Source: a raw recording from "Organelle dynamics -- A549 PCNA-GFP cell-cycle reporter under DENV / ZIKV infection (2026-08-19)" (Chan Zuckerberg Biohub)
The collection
Live A549 human lung adenocarcinoma cells, endogenously tagged with PCNA-GFP, were filmed uninfected (well B2) or with Dengue (B3) or Zika virus (B4) at MOI 5, 25 fields per condition, to follow organelle and cell-cycle dynamics during infection. Cells were seeded at 70,000 per well and imaged in 3D on the mantis label-free and light-sheet microscope. Each condition is one well; its fields may overlap and are not independent replicates.

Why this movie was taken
It is one of the Zika fields, not chosen for what it shows, and may be uneventful. Left: PCNA fluorescence (white), a reporter of S-phase DNA replication foci. Right: label-free phase of the same field, one plane. No channel reports which cells are infected. 67 frames, 30 min apart, 5 to 38 h after infection, so virus addition is not filmed; 0.227 µm per pixel. The fluorescence is a projection that may not span the whole cell depth, shown at reduced size with gamma 0.55 and fixed contrast; the brightest parts can saturate. Bleaching, drift and focus are uncorrected.

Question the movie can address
Do PCNA signal and pattern, cell division, or cell and nuclear shape and number change over time after Zika exposure, and if so when and in which cells?

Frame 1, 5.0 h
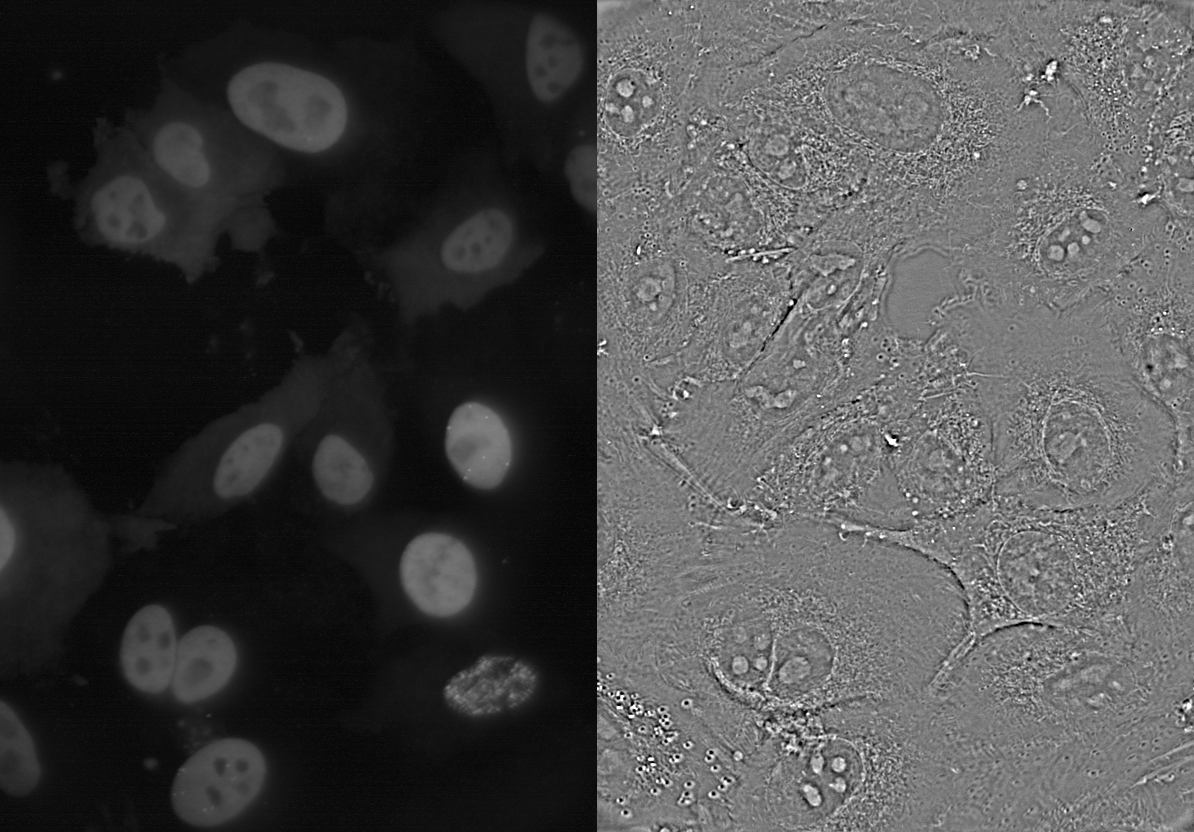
These A549 lung carcinoma cells form a spread, nearly confluent sheet, and PCNA-GFP shows where each stands in the cell cycle. PCNA is the clamp that holds polymerases on DNA. It is diffuse in the nucleus outside S phase and gathers into foci where DNA is replicating. Zika replicates in the cytoplasm on remodelled ER, so any effect on PCNA or division would be indirect; the movie asks whether one appears.

At 5 h the cycle looks unsynchronised. One nucleus low in the field is packed with PCNA foci throughout its interior, so it is in S phase, though one frame cannot fix how far along. A brighter nucleus above it has only a few sharp spots in a diffuse pool, probably finishing replication. Most others are smooth with dark nucleoli, fitting G1 or G2, which one frame cannot separate. Two abutting nuclei seem to share one cytoplasm, suggesting a binucleate cell. Several nuclei visible in phase, left of centre, have almost no PCNA signal, so reporter level varies and its absence is not evidence of infection.

No cell is rounded in mitosis or plainly dying. Granular organelles surround most nuclei, and one cell at the lower edge holds many round droplets or vacuoles, which cannot be attributed to virus this early.

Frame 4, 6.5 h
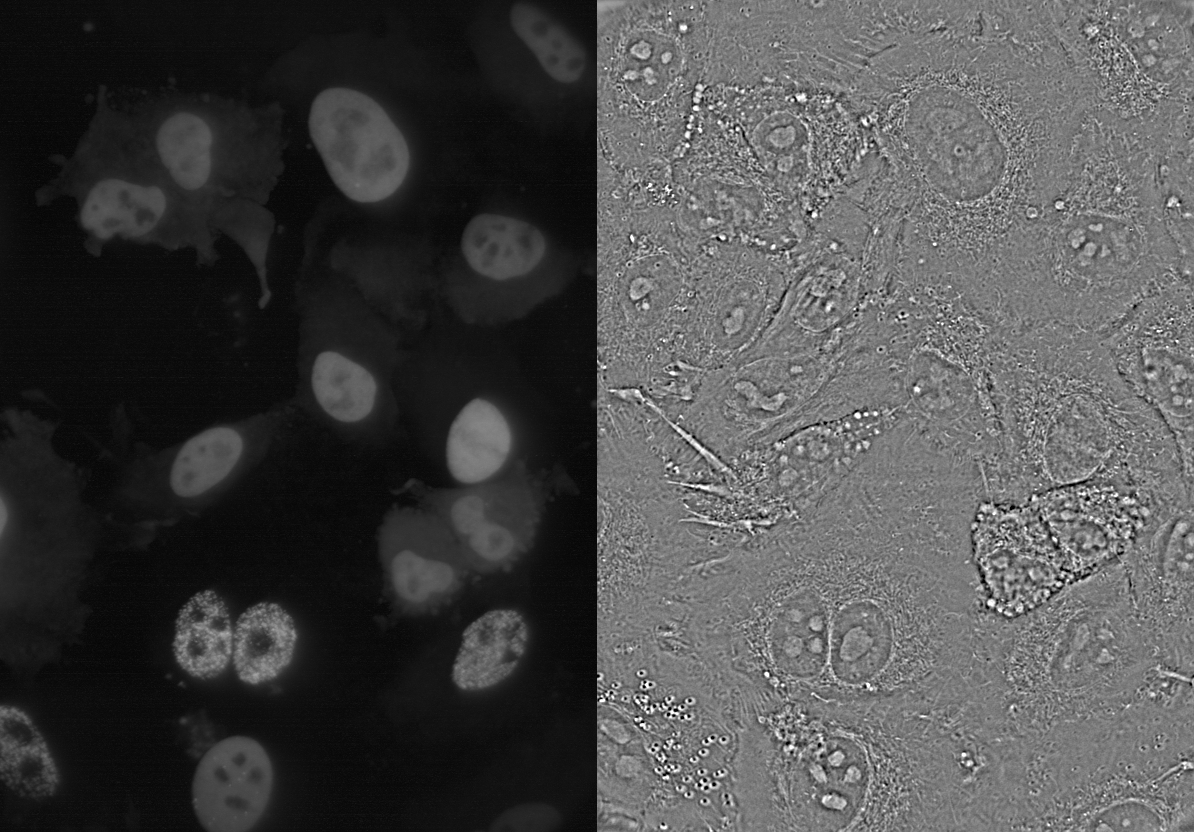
The cells are still cycling, and three different transitions show in 90 minutes. The smooth, bright nucleus right of centre was in G2: its cell rounds up by 5.5 h and PCNA floods the whole cell as the nuclear envelope breaks down. By 6.0 h two blebbing daughters have formed, and by 6.5 h they are respreading with PCNA concentrating in small, irregular new nuclei.

The paired nuclei go from smooth to faintly speckled to packed with foci, entering S phase together. This supports one binucleate cell, whose shared cytoplasm probably supplies a common trigger. A nucleus at the lower left edge also fires. The spotted nucleus above the dividing cell loses its last foci, as expected on passing from S into G2. The nucleus already replicating low in the field resembles these new entrants, so it is probably early in S.

Nothing here suggests a block to replication or division, though these cells' infection status is unknown.

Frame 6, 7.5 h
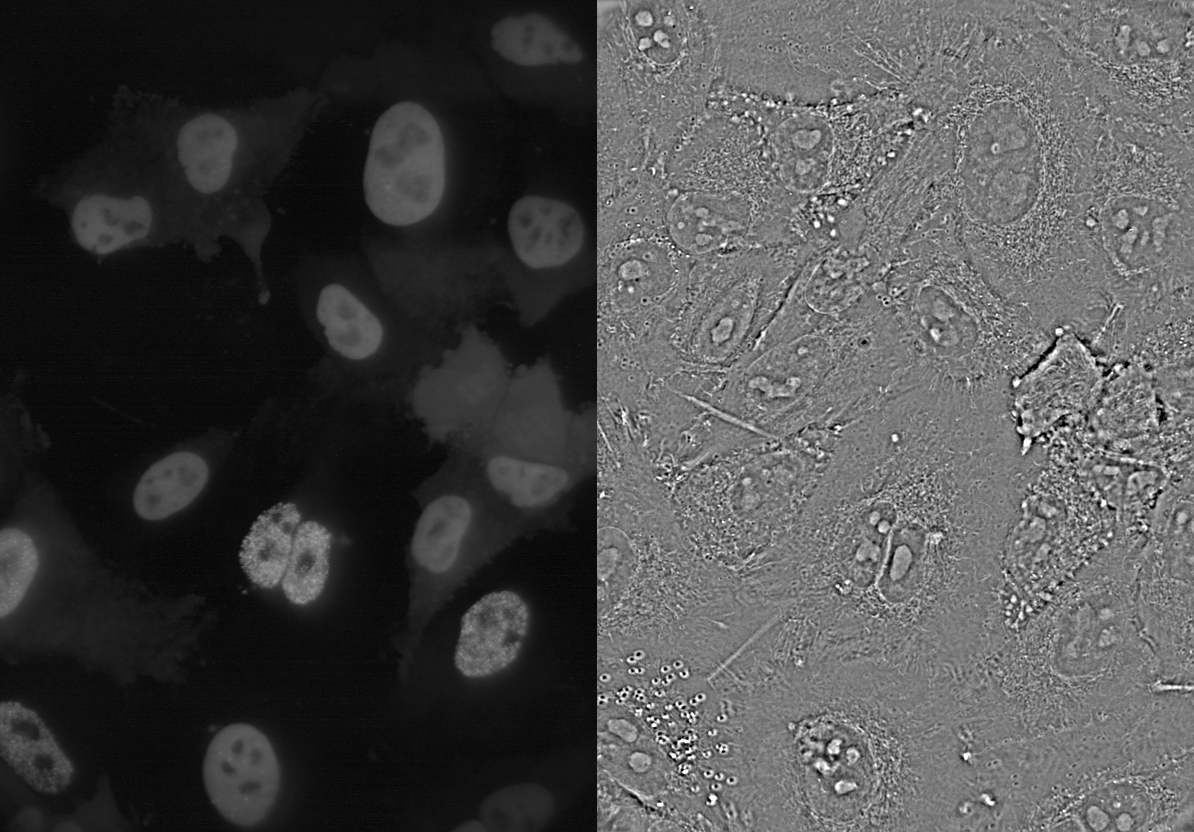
A second cell divides, the one whose last PCNA foci vanished earlier. At 6.5 h its nucleus is bright and nearly without nucleoli, probably close to mitosis. By 7.0 h the cell is round and PCNA fills it, so the nuclear envelope has broken down. By 7.5 h two ragged-edged daughters are spreading, with PCNA still diffuse and no clear nuclei, so envelope rebuilding and import probably lag cleavage. If its spots at 5 h marked active replication, G2 lasted under two hours. That is short, so some may have been PCNA lingering on finished DNA.

The first daughters show the next step: they flatten and elongate, and their lobed nuclei become smoother as PCNA drains from the cytoplasm.

The binucleate cell's two nuclei remain in S phase together, with foci now finer and less contrasted, and shift toward the dividing cell pressed side by side. Mitotic entry and replication thus continue at 7.5 h, though infection status remains unknown.

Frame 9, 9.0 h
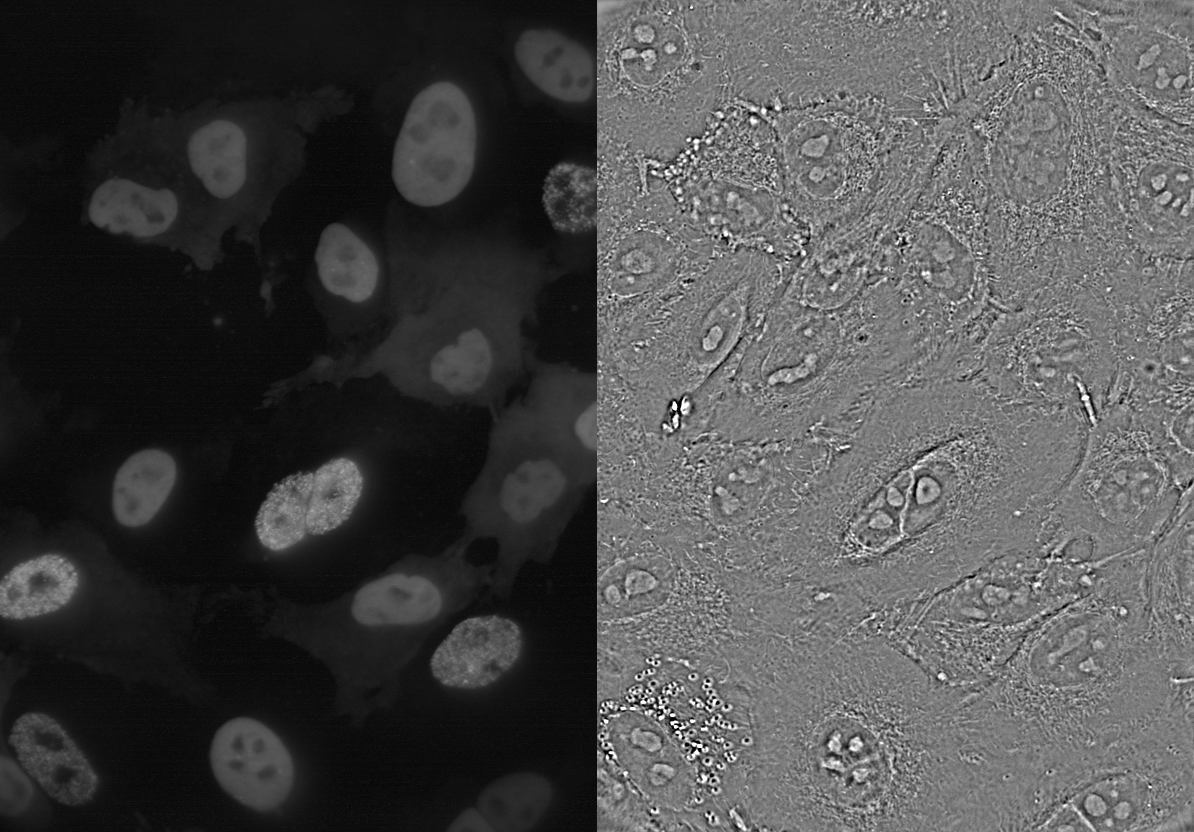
The second pair of daughters now rebuilds its nuclei. By 8.0 h PCNA rises just above the cytoplasmic level in small, lobed nuclei, and the contrast grows through 9.0 h. This supports the idea that envelope closure and import lag cleavage. Cytoplasmic PCNA is still plain 90 minutes later, so the redistribution is gradual. Meanwhile the sisters flatten and move apart, one trailing a long ragged process, probably as adhesions re-form.

Two more cells enter S phase. The nucleus at the left edge, largely smooth at 7.5 h, is full of foci by 8.0 h. The one at the upper right is smooth at 8.0 h, faintly spotted at 8.5 h and packed with bright foci at 9.0 h, so origins become widely active within about an hour.

The binucleate cell elongates and its nuclei turn together, still pressed side by side and both replicating, now at least 2.5 hours into S. Entry into and progress through S continue without visible sign of a block, though infection status remains unknown.

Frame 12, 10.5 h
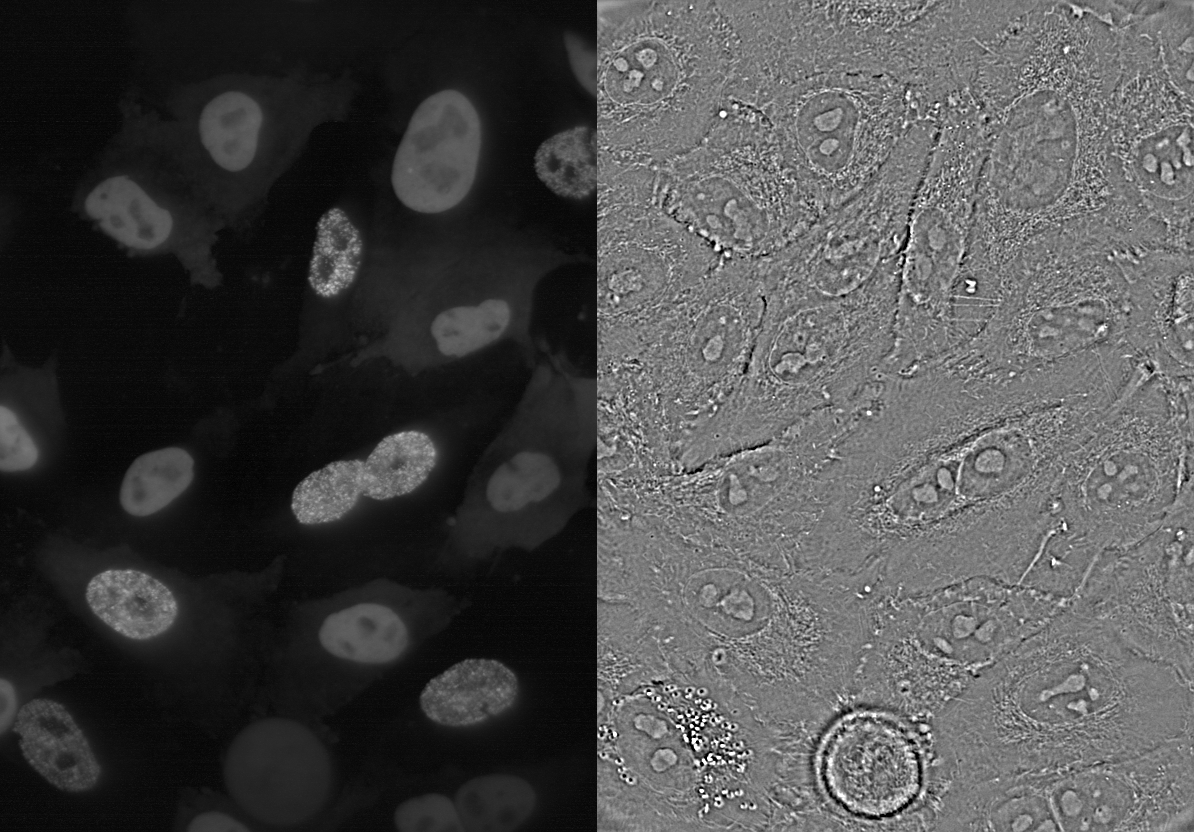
A third cell enters mitosis. The large nucleus near the lower edge is smooth, with distinct nucleoli, until 9.5 h. By 10.0 h PCNA fills a cell that is still angular and drawing in its edges on fine retraction fibres, and by 10.5 h the cell is round. Envelope breakdown thus comes before full rounding. Because nucleoli were present no more than 30 minutes before, they probably dissolve late and quickly, so a nucleus with clear nucleoli may still be close to division.

Another cell starts S phase. The nucleus above centre is smooth at 9.0 h, mottled at 9.5 h and packed with foci by 10.0 h, while the cell narrows between its neighbours. The binucleate cell's nuclei slide apart until only their tips touch, yet both keep fine foci at least 4 hours into S, probably still under one shared cytoplasmic control.

The latest daughters' nuclei stand out more from the cytoplasm, consistent with continuing import. Replication and mitotic entry persist at 10.5 h, in cells of unknown infection status.

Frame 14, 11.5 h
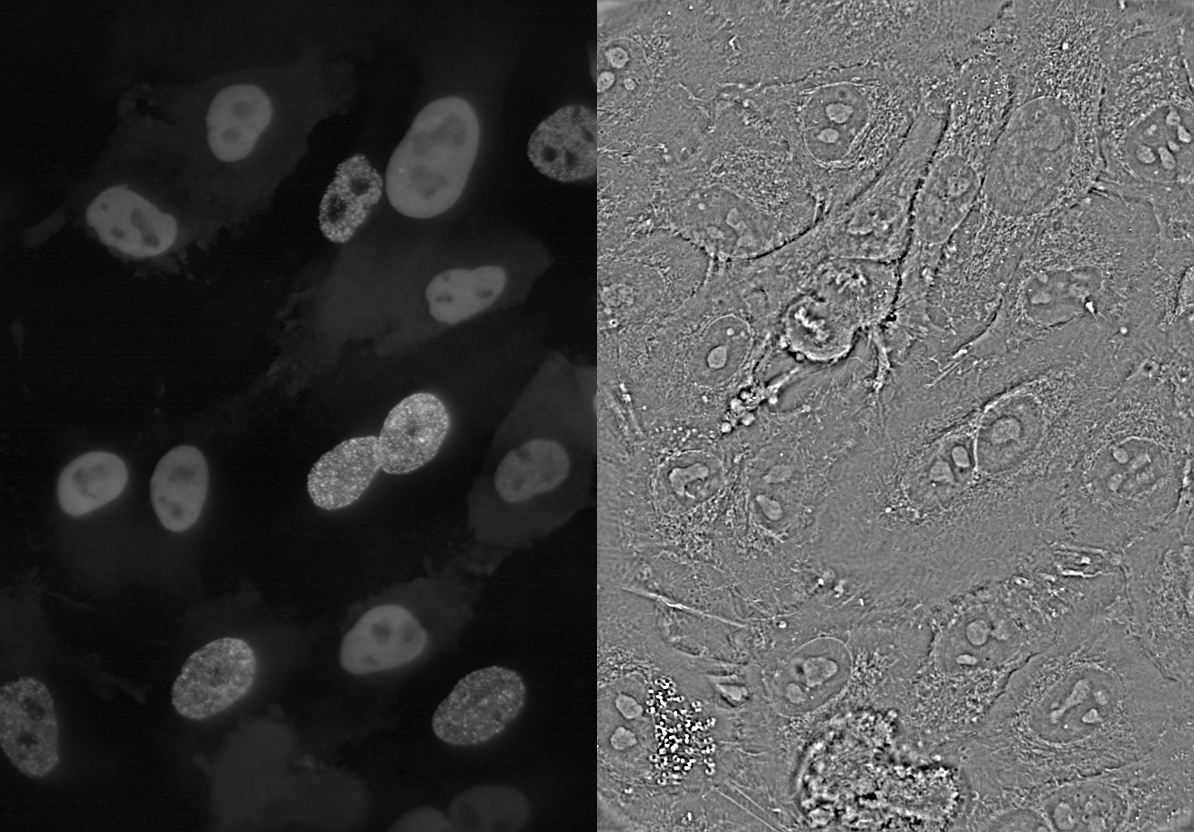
The third mitotic cell now leaves mitosis. It stays round through 11.0 h, and by 11.5 h it has become a wide, blebbing, lobed mass with PCNA still diffuse. This fits anaphase or cytokinesis, when the contracting cortex blebs, though separate daughters are not yet clear. PCNA had already filled the cell at 10.0 h, so envelope breakdown to division took roughly 1 to 1.5 hours, with no sign of prolonged arrest.

A nearly PCNA-negative cell above centre probably divides too. Its distinct nucleoli at 10.5 h give way to a granular nucleus at 11.0 h. By 11.5 h the cell has contracted, with dense clumps inside, retraction fibres and blebs at one end. Early death could look similar, so respreading daughters are needed to confirm mitosis. If it is mitosis, low reporter signal does not mark a non-cycling cell.

The binucleate cell's nuclei still replicate together, at least 5 hours into S. Cycling continues at 11.5 h, in cells of unknown infection status.

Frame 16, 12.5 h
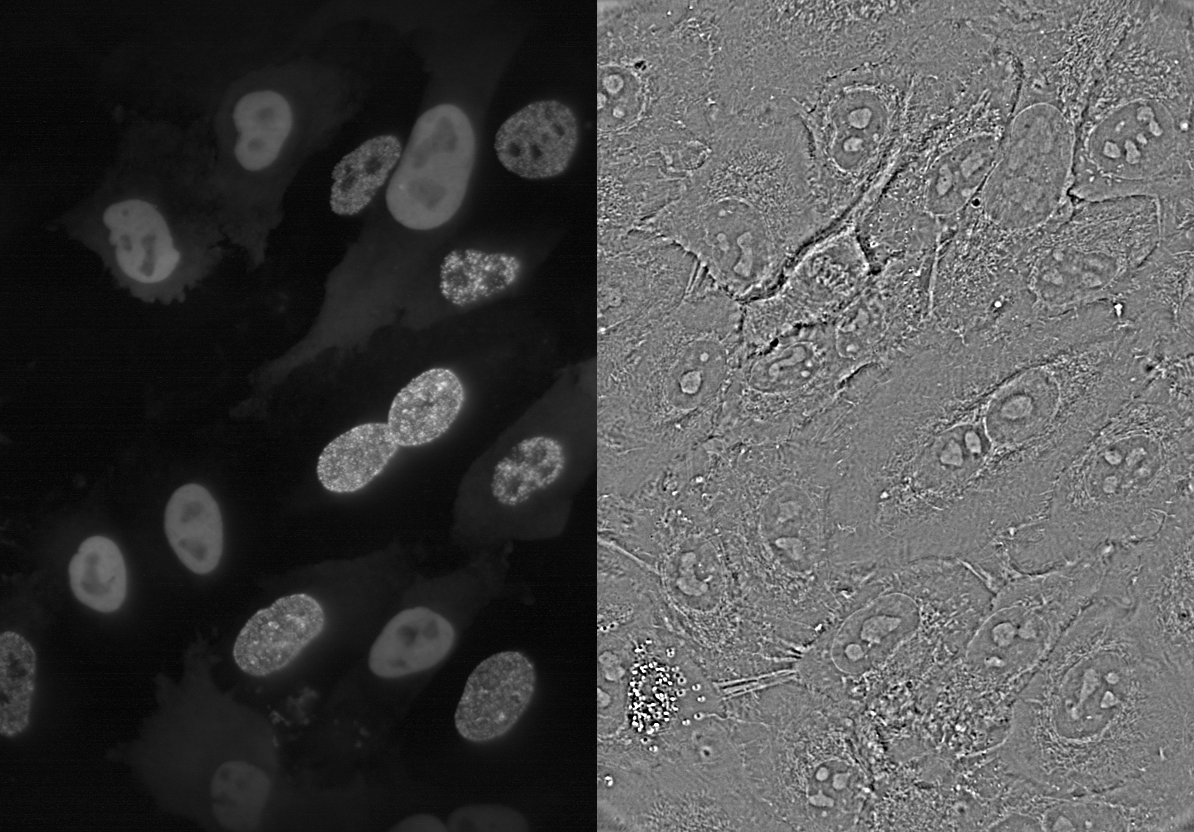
Two cells right of centre enter S phase almost together. Both nuclei are smooth at 11.5 h, speckled at 12.0 h (the lower one more strongly) and full of coarse, bright PCNA foci at 12.5 h. They are the daughters of the second division, which cleaved by 7.5 h, so these sisters spent only about 4.5 hours in G1. The first division's visible daughter, born 1.5 hours before them and now below the binucleate cell, stays smooth, so G1 length differs widely between neighbours.

The third mitotic cell has finished dividing and flattened. By 12.5 h at least one small nucleus has nucleoli and PCNA rising above the cytoplasm, while its sister is not clear here. The PCNA-poor cell spreads into two small nuclei, which become clearer by 12.5 h. This favours mitosis over death, so low reporter signal does not mark an arrested cell. Another PCNA-poor cell just above them now pulls in its edges, for a reason not yet clear.

The binucleate cell's foci become larger and more clumped about 6 hours into S, probably as replication shifts toward later-replicating chromatin. No block is evident, though infection status remains unknown.

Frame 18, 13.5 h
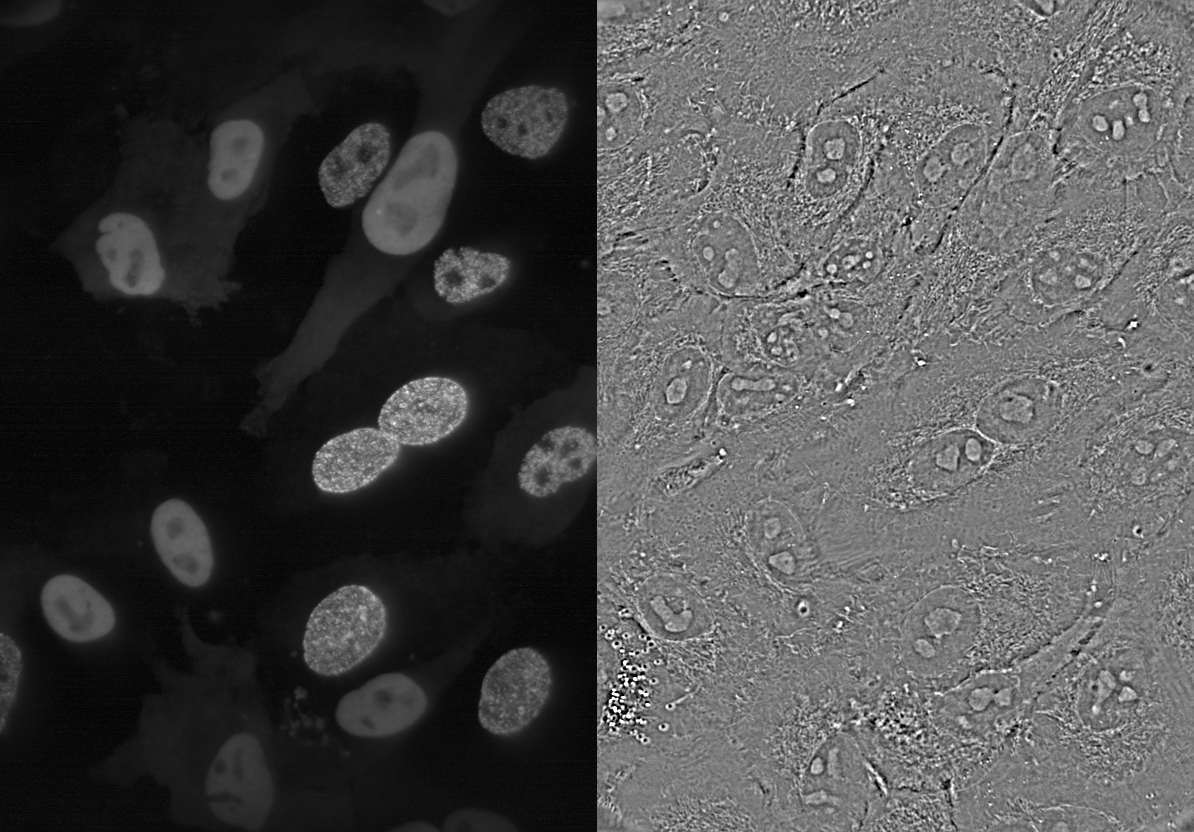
The second PCNA-poor cell has probably divided too. Contracted with dark, drawn-in edges at 12.5 h, it has respread by 13.0 h. By 13.5 h about four small nuclei, several with many small nucleoli, occupy the space previously held by this cell and the first PCNA-poor pair. Multiple small nucleoli fit recent mitotic exit, when nucleoli re-form at separate sites before fusing, but its metaphase and cleavage were not seen, and the crowding leaves the parentage uncertain.

The binucleate cell's nuclei still replicate together, about 7 hours into S. Foci now line the nuclear rim as well as the interior, which supports the shift toward later-replicating, periphery-associated chromatin. In the probable sisters on the right, foci persist and become finer in the lower nucleus, so S phase is proceeding.

The third mitotic cell's visible daughter keeps importing PCNA, its nucleus enlarging and standing out more from the cytoplasm. No PCNA-bright cell newly enters S phase or mitosis, too short a lull to imply a viral effect.

